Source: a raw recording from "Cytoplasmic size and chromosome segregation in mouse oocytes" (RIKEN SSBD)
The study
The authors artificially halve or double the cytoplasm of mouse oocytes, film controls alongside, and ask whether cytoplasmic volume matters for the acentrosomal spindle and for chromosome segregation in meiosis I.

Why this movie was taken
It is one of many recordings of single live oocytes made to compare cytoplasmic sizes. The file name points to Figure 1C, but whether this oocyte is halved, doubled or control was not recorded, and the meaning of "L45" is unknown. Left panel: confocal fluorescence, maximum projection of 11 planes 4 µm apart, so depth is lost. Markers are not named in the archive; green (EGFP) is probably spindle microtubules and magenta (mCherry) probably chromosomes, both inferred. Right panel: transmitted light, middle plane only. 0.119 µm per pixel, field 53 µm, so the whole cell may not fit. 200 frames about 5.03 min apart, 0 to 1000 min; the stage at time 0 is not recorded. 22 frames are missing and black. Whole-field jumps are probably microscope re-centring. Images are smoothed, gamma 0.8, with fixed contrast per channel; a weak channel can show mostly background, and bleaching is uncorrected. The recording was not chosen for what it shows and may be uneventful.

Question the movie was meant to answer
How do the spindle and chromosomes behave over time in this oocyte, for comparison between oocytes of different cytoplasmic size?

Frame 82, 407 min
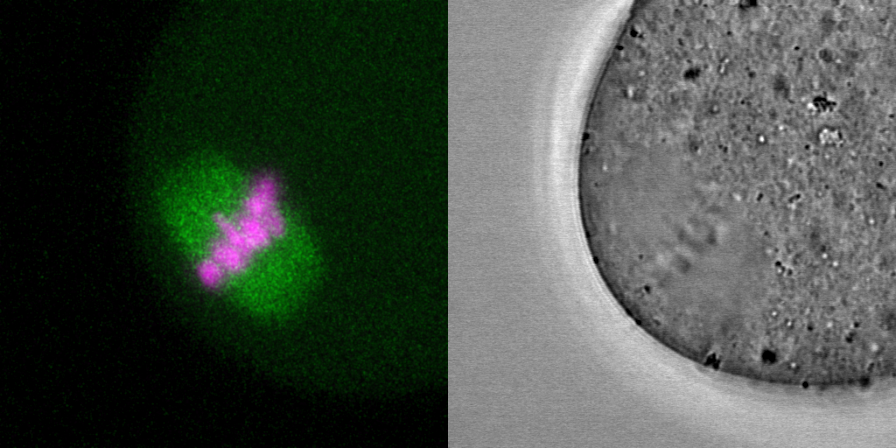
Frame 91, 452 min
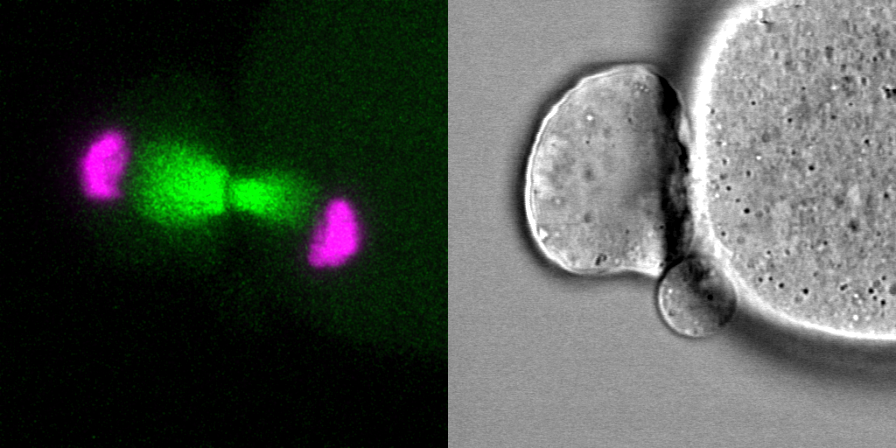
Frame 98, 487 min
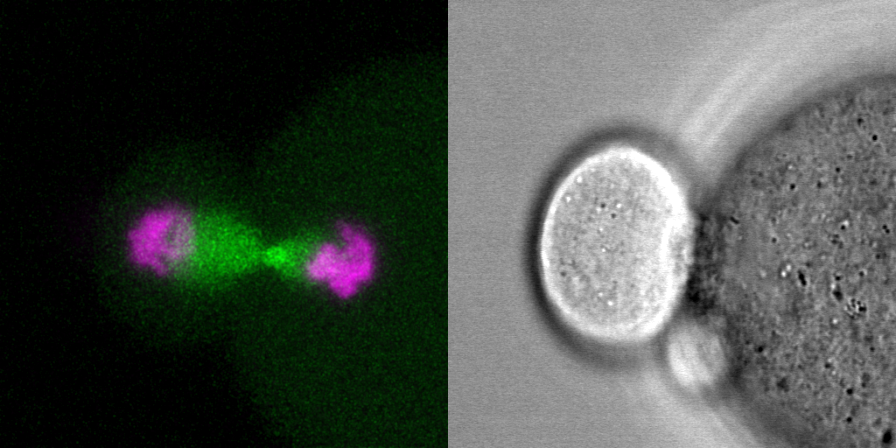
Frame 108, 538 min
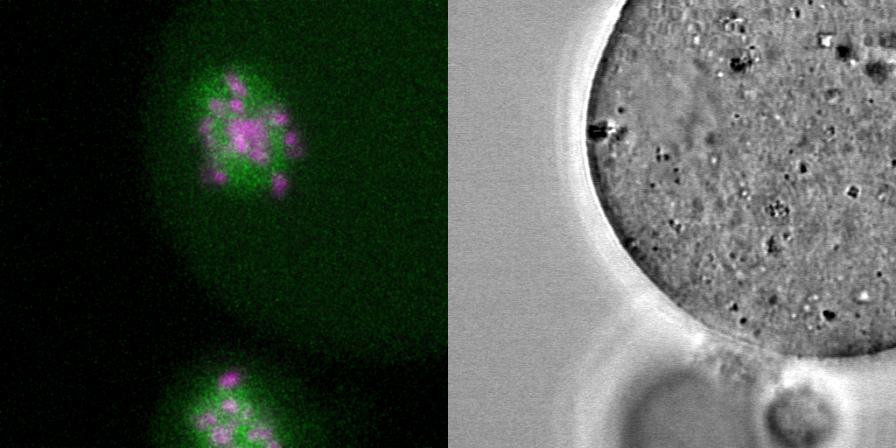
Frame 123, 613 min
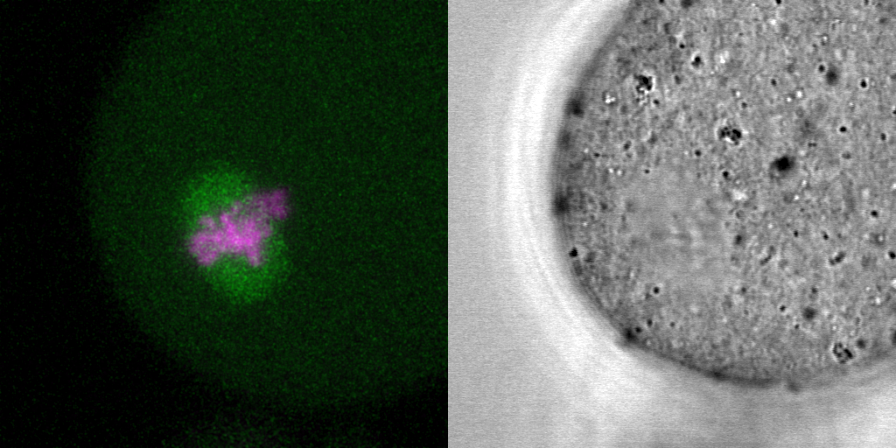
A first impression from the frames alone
A spindle lying along the cortex yields two protrusions in meiosis I, and the one that receives no detectable chromatin also becomes a separate-looking body. Frames: anaphase I begins with the spindle roughly parallel to the cortex, and two protrusions bulge at 422-427 min. One takes in a chromosome set and becomes the polar body. By 452 min a round body about 9 µm wide sits beside it, and it persists to 543 min with no detectable chromatin or spindle signal. Established knowledge: paired protrusions over a parallel spindle are described for anaphase II, where each chromosome set signals to the nearby cortex. Inference: each anaphase I set may have induced its own cap, and the second was pinched off after its chromosomes swung inward. Cytokinesis would then have closed around a chromatin-free lobe, a meiosis I counterpart of the anaphase II behaviour. Several frames between the bulges and the fragment are not on these sheets, so the lineage is probable rather than proven.

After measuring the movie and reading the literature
Egg sheds a chromosome-free body beside polar body
In two of three mouse eggs that could be followed through the first division, a round body with no visible chromosomes appeared beside the polar body and lasted for hours; it probably came from a second bulge of the egg surface, but that could not be traced without a break.

First, what could not be tested: there is no end-on spindle for comparison, no actin, Ran or myosin marker, and no separate z planes. Spindle tilt as the cause, induction of the lobes by chromosomes, and closure of the neck are therefore inferences. In none of three scorable oocytes could one identified lobe be followed without a break into the final body.

What is seen is still striking. In the main movie the spindle lies nearly along the cortex (8-14° from tangent; 5° in early anaphase) with both chromosome sets about equally close to the edge. The cortex is indented at frame 84, and two lobes stand side by side at 85-86. The larger takes one set. From frame 88 a round body 8.9 µm wide sits beside the polar body and lasts to at least frame 112. It holds green-labelled cytoplasm but no detectable chromatin: red maximum 8-9, against saturation over polar-body chromosomes. Frame 87, however, shows two small protrusions besides the large lobe. Position favours the one still attached to the oocyte, but not uniquely.

L30 repeats the body and has the clearest early sequence: each set under its own shoulder with a furrow between (frame 75), then an empty ball where the upper set had been (76-78). A similar-sized body without visible chromatin is present at 113-198, after overlapping the polar body at 84-96. L11 shows several lobes and later small bodies, suggestive only. L20 is not testable. So the body is present in 2 of 3 scorable oocytes.

Against the reading: more than two lobes in 2 of 3 oocytes; a non-monotonic distance of the retained set from the edge (9.5, 11.6, 15.0, 10.4 µm at frames 85, 86, 88, 91); and variable projected angles after anaphase onset. Maximum projection affects angles and distances, but cannot create a body seen in single-plane transmitted light.

The nearest known work is anaphase II, where two protrusions form and the empty one collapses (PMC8448345). In meiosis I, non-perpendicular spindles furrow early (PMC6168559). A persistent chromosome-free meiosis I body was not found in the passages read, though the source paper itself could not be opened. I put the vacated-lobe explanation at about 0.5, and blebbing beside the furrow in apparently zona-free oocytes at about 0.3. Scoring such bodies against spindle angle in zona-intact and zona-free oocytes, with z-resolved actin and myosin, would decide.

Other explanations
1. Non-specific cortical blebbing beside the furrow (about 0.3). Other oocytes touch with no visible zona and may have been manipulated (inference), so nothing confines the surface. For: more than two lobes in 2 of 3 oocytes. Against: in L30 the shoulder lies over its own chromosome set before it empties.
2. Budding from the polar body (about 0.13). For: the blurred ball of frame 87 lies nearest the large lobe; first polar bodies can fragment (established knowledge). Against: side-by-side lobes exist at 85, and the body at 88 matches a lobe still attached to the oocyte better.
3. Pre-existing fragment or debris (under 0.05). None in sampled frames before 84; the body carries the oocyte's green label. Other z planes were not visible in transmitted light.
4. Imaging artefact (under 0.02). The body is seen in single-plane transmitted light and in green through many refocusings. Projection can distort angle and distance, not create the body.
5. Effect of altered cytoplasmic size: cannot tell; oocyte type unrecorded.

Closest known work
Nearest: PMC8448345 (opened), anaphase II in mouse eggs. Same: furrow facing the central spindle, a protrusion over each DNA cluster, rotation, one protrusion takes DNA. Differs: meiosis II, and the empty protrusion collapses. Left as new: in meiosis I, a chromatin-free body persists (2 oocytes), probably from an uncollapsed lobe.
PMC6168559 (opened): meiosis I. Most spindles start perpendicular; non-perpendicular ones furrow about 10 min earlier, midzone-cortex 7.1 against 23.8 µm. Cites two empty protrusions in MII and conflicting reports of parallel MI spindles. No paired lobes or chromatin-free body in the passages read.
PMC3690527 (opened): Cdc42-GTP and N-WASP over both anaphase II protrusions, later only in the polar body; an MI cap over the segregating homologues. No MI fragment in the passages read.
PMC3179692 (opened): MII eggs; cap protrusion and unilateral furrow rotate the spindle.
PMC7341875 (opened): Nampt depletion in MI gives wide bulges and large polar bodies by deep furrowing; no second body in the passages read.
Polar-body fragmentation reports: only titles and openings seen.

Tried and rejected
Simple two-lobe lineage: frame 87 has a third protrusion, so the second bulge of 85-86 cannot be followed uniquely. Pre-existing fragment: not seen. Chromatin in the main-movie body: none above a few grey levels. L30 intensities at 118 and 131 were red mean 5.6-5.7, maximum 18-25, green 28, discarded because the disc overlaps the oocyte; frame 144 gave red mean 2.1, maximum 19 (outside 1.1), green 8.0 (outside 3.0). Angle against fragment: not testable. L11 gave 44, 28, 46 and 9° at frames 110, 112, 114 and 115, with lobes beneath the cell, so its projected angle is unreliable. L20: tracker changes cell.

